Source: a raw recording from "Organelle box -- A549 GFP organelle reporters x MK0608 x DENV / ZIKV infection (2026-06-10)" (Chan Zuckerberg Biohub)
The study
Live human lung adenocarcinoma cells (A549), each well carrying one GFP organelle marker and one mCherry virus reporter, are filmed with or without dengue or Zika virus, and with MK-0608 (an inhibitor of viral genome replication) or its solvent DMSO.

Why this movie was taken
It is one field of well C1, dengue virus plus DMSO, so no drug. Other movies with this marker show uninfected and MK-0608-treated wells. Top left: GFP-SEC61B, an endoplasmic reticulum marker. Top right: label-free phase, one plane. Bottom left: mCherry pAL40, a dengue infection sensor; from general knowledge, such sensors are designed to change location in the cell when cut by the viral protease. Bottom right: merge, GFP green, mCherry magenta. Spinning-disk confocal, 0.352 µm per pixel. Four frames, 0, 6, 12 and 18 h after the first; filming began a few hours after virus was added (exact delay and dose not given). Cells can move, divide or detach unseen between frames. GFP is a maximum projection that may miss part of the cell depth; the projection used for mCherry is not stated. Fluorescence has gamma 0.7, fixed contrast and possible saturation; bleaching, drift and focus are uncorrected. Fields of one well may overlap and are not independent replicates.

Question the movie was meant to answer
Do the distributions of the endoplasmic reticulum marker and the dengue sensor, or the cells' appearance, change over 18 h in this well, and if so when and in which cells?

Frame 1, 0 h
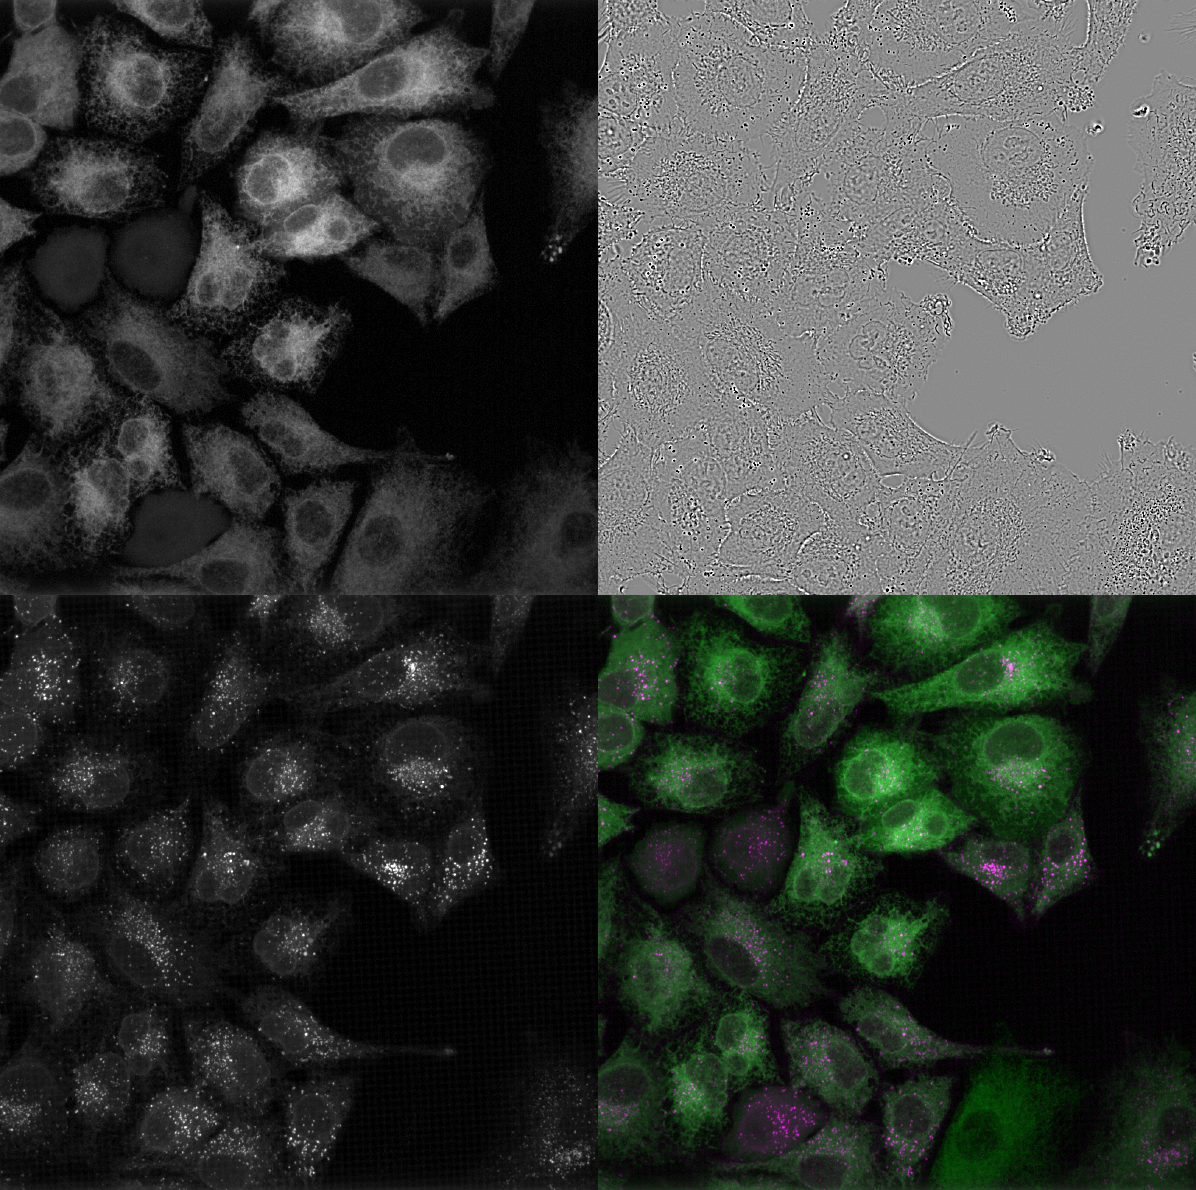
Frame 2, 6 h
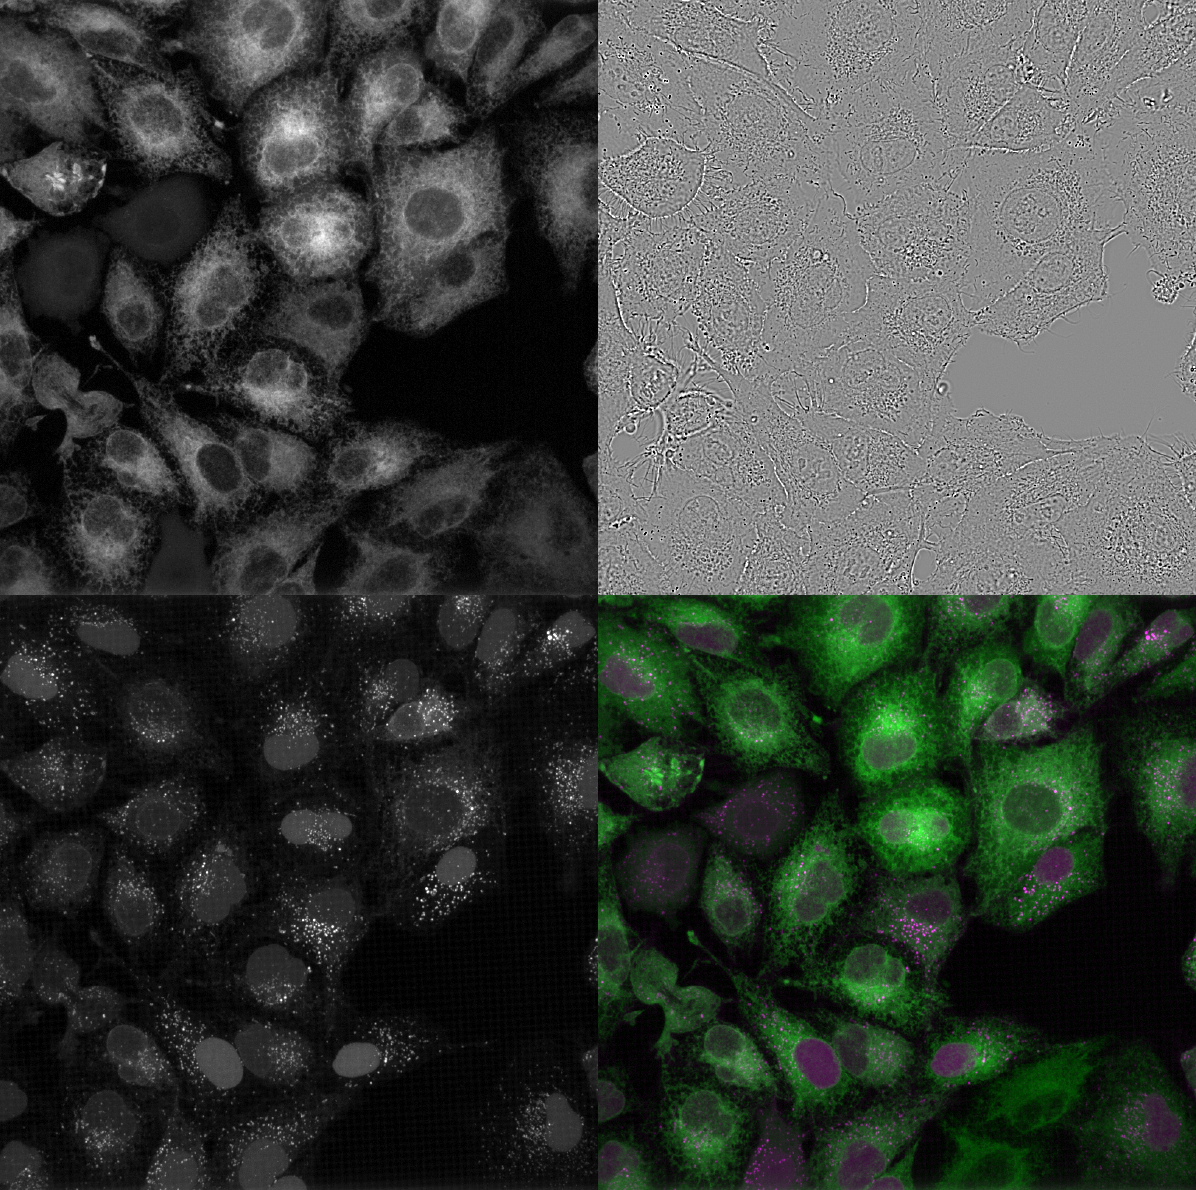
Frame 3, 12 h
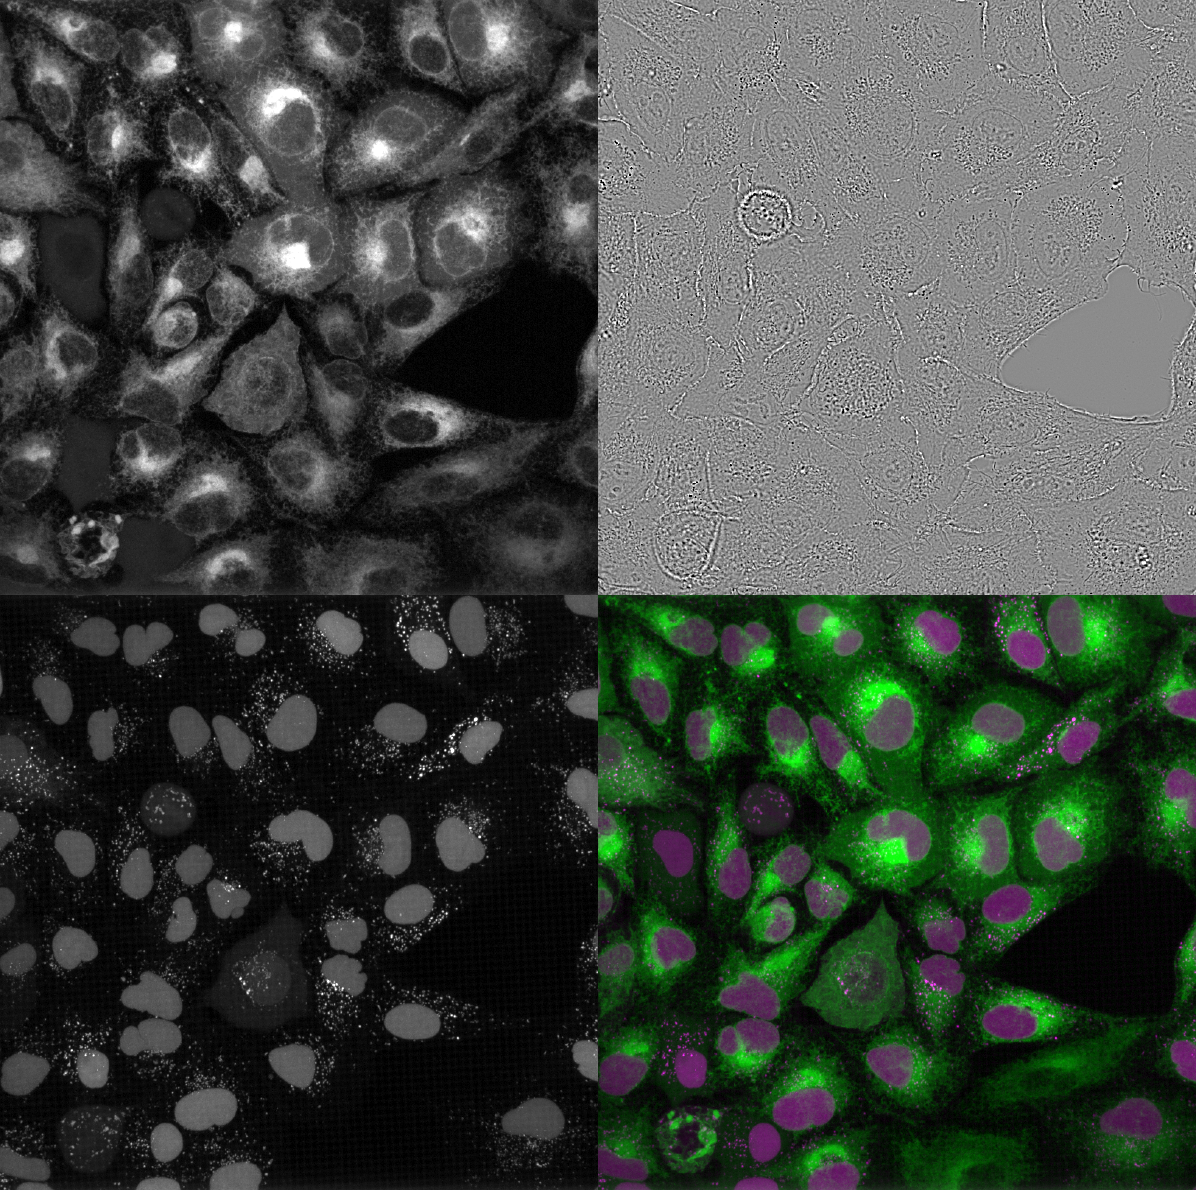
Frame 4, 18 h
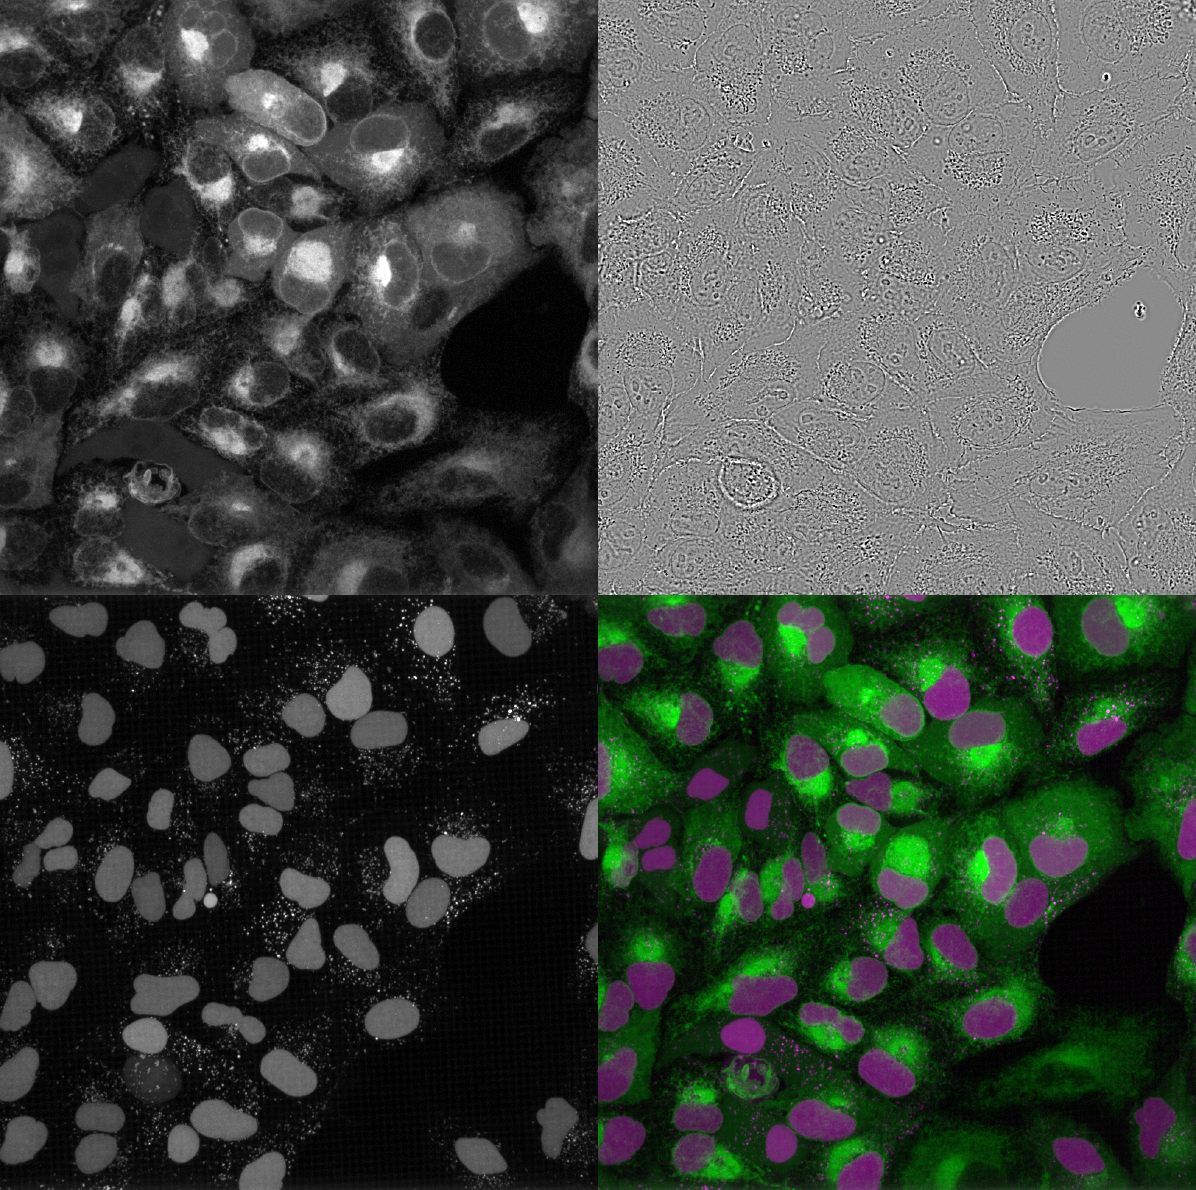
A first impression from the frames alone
SEC61B collapses into a compact mass indenting the nucleus, after the protease sensor has switched. Frames: at 6 h many nuclei are sensor-filled but most ER is still a rim plus lacy network. By 12 h the ER forms a dense mass at one side of the nucleus. By 18 h it is more compact, and in one central cell about as large as its nucleus, with a sharp edge. Established: flaviviruses gather ER into perinuclear replication compartments. Inference: a threshold of viral protein, above that needed for protease activity, triggers a fairly abrupt collapse between 6 and 12 h. The abruptness and the sharp boundary are less expected than the gathering itself, and could reflect membrane zippering or stacking rather than simple accumulation.

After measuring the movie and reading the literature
Dengue packs the ER beside the nucleus
In one well of dengue-infected lung cells the endoplasmic reticulum gathers into a dense lump beside the nucleus, mostly between 6 and 12 hours of filming, whereas in the single drug-treated infected field analysed a viral-protease sensor switched strongly in nine measured cells and none of them formed a lump.

What could not be tested comes first: there is one untreated infected well and one drug field, no stain for viral proteins or dsRNA, and a 6 h gap between frames. Cause and mechanism are therefore inferred.

In dengue-infected A549 cells without drug, the ER starts as a lacy network with a nuclear rim. By 12 h many cells have gathered it into a dense body at one side of the nucleus. A dense peak (index >3) was found in 0/30, 4/53, 55/97 and 62/106 cells at 0, 6, 12 and 18 h across three fields of one well, against 9/279 cell-time points in two uninfected fields (pooled by me). The observation is real and infection-dependent. The maximum projection may exaggerate density and edges, but the controls share it.

That compaction follows sensor switching is only weakly supported: 0/6 clearly switched cells had masses at 6 h, and most cells gained both signals in the same unseen gap. Other parts of the description fail. Paired cells showed no further compaction from 12 to 18 h. Nuclear indentation was as common in cells without masses. 'Abrupt' and 'sharp' are beyond the sampling.

The informative comparison is the infected field with MK-0608, which blocks genome replication. Many nuclei fill with sensor late, some more brightly than in the untreated well, yet the ER remains a network. At 18 h, among strongly switched cells, 0/9 drug-treated and 36/65 untreated cells had masses. GFP brightness does not explain this, and three drug-treated cells recognisable for 6 h after switching stayed mass-free. In these cells a switched sensor was thus not accompanied by compaction. This fits the reader's threshold idea but does not show a threshold: 38/98 switched untreated cells also lack a mass by the index, the index does not track sensor signal consistently, and time lag or a well effect remain possible. Nine cells from one field, perhaps including sisters, are few.

The gathering itself is known. PMC10754076 describes perinuclear replication compartments of 50-300 µm2 in Zika and dengue, rising with viral RNA. PMC9640912 pairs a nuclear protease sensor with live ER in dengue. What is left as new is the sensor/ER dissociation under a nucleoside inhibitor, which I did not find in openly licensed papers. No paper accompanies the record. Next: the remaining drug fields, 20 min sampling, dsRNA and NS4B staining, and electron microscopy.

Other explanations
1. Time lag only: drug-field cells switched late and masses would follow. For: only 4 drug cells were above 0.12 at 12 h. Against: three of them recognised 6 h later lack masses, while C1 went from 4/53 to 55/97 in one 6 h gap. About 35%.
2. MK-0608 or well effect on ER itself: uninfected + drug looks like uninfected DMSO, so no general effect is seen, but a well effect cannot be excluded with one drug field. About 10%.
3. Membrane zippering/stacking or crystalloid ER from GFP-SEC61B overexpression: dense bright masses fit; light microscopy cannot separate stacks from convoluted membrane. Bright uninfected cells mostly lack such masses, so overexpression alone is unlikely; as the structure inside an infection mass, untested. About 15% as main driver.
4. Rounding, crowding or death: most masses are in spread cells. Under 5%.
5. Projection, display or excerpting: a maximum projection makes thick perinuclear ER brighter and may exaggerate mass density, area and edge; gamma was inverted for measurement, and clipping lowers peaks. Controls with the same processing, fixed contrast and crowding show no rise, so it does not create the difference. Under 3%.
6. Mass before or without the sensor: five later low-signal index >3 detections in C1_12 (some possibly the same cell at two times) have nucleus/cytoplasm ratios about 4-12 and look like low expressers already switched; two low-signal 6 h cells have diffuse perinuclear ER. Masses before switching are not excluded in unseen gaps.

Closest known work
PMC10754076, nearest (opened, passages read): flaviviruses concentrate ER in perinuclear main replication compartments of 50-300 µm2; live Zika imaging from about 16 to 28 h shows clusters growing, merging and converging, with the rise from 16 h synchronous with viral RNA; dengue shown too; NS1-4B expression suffices. Same: form, size, perinuclear place. Differs: mostly Zika; no protease sensor in passages read; inhibitors are bortezomib and a lipid-synthesis blocker.
PMC9640912 (opened, passages read): ER-anchored sensor enters nucleus from about 8 h of dengue infection; perinuclear ER signal rises with it. Same: sensor plus live ER. Differs: U2OS, intensity not compaction, no nucleoside inhibitor in passages read; its positive sensor-ER correlation was not consistently seen within C1 fields here.
PMC7708840 (opened): dense ER crescent with dsRNA and Sec61beta-GFP in fixed Zika-infected U87 cells.
PMC13577408 (opened): atlastin-2 tethering organises replication sites; bears on zippering.
PMC11271582 (opened): NS4B inhibitors block new vesicle packets; different drug class.
PMC11915877 (not opened, abstract opening): JEV NS1 concentrates ER.
Left as new: sensor-positive cells without ER masses under a nucleoside inhibitor, 0/9 in one field; not found in these searches.

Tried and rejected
A first ring-based index mixed in cell-free areas and GFP-low cells; it was replaced by the neighbourhood index, which is still contaminated by bright neighbours. At 0 and 6 h it flagged 2/9 and 3/11 drug-field cells, not checked by eye, so small early counts are unreliable. A sensor cut of 0.08 flags 24-38% of uninfected cells at 6-18 h; 0.12 flags 7/230 in those frames; 0.2 flags none. Index cuts of 2.5 and 3.5 keep the 18 h contrast at sensor >0.2: 45/65 v 1/9 and 32/65 v 0/9. Nuclear solidity did not correlate with the index in any C1 field at 12 or 18 h. Reliable 6 to 12 h tracking was not done. Folders other8 and other9 were already in the sandbox; I had not opened them and their identity was unconfirmed, so they were not used. The five-movie limit was reached, so a second drug field could not be run. My first draft attached p=0.0003 to the counts; it belongs to the index comparison.

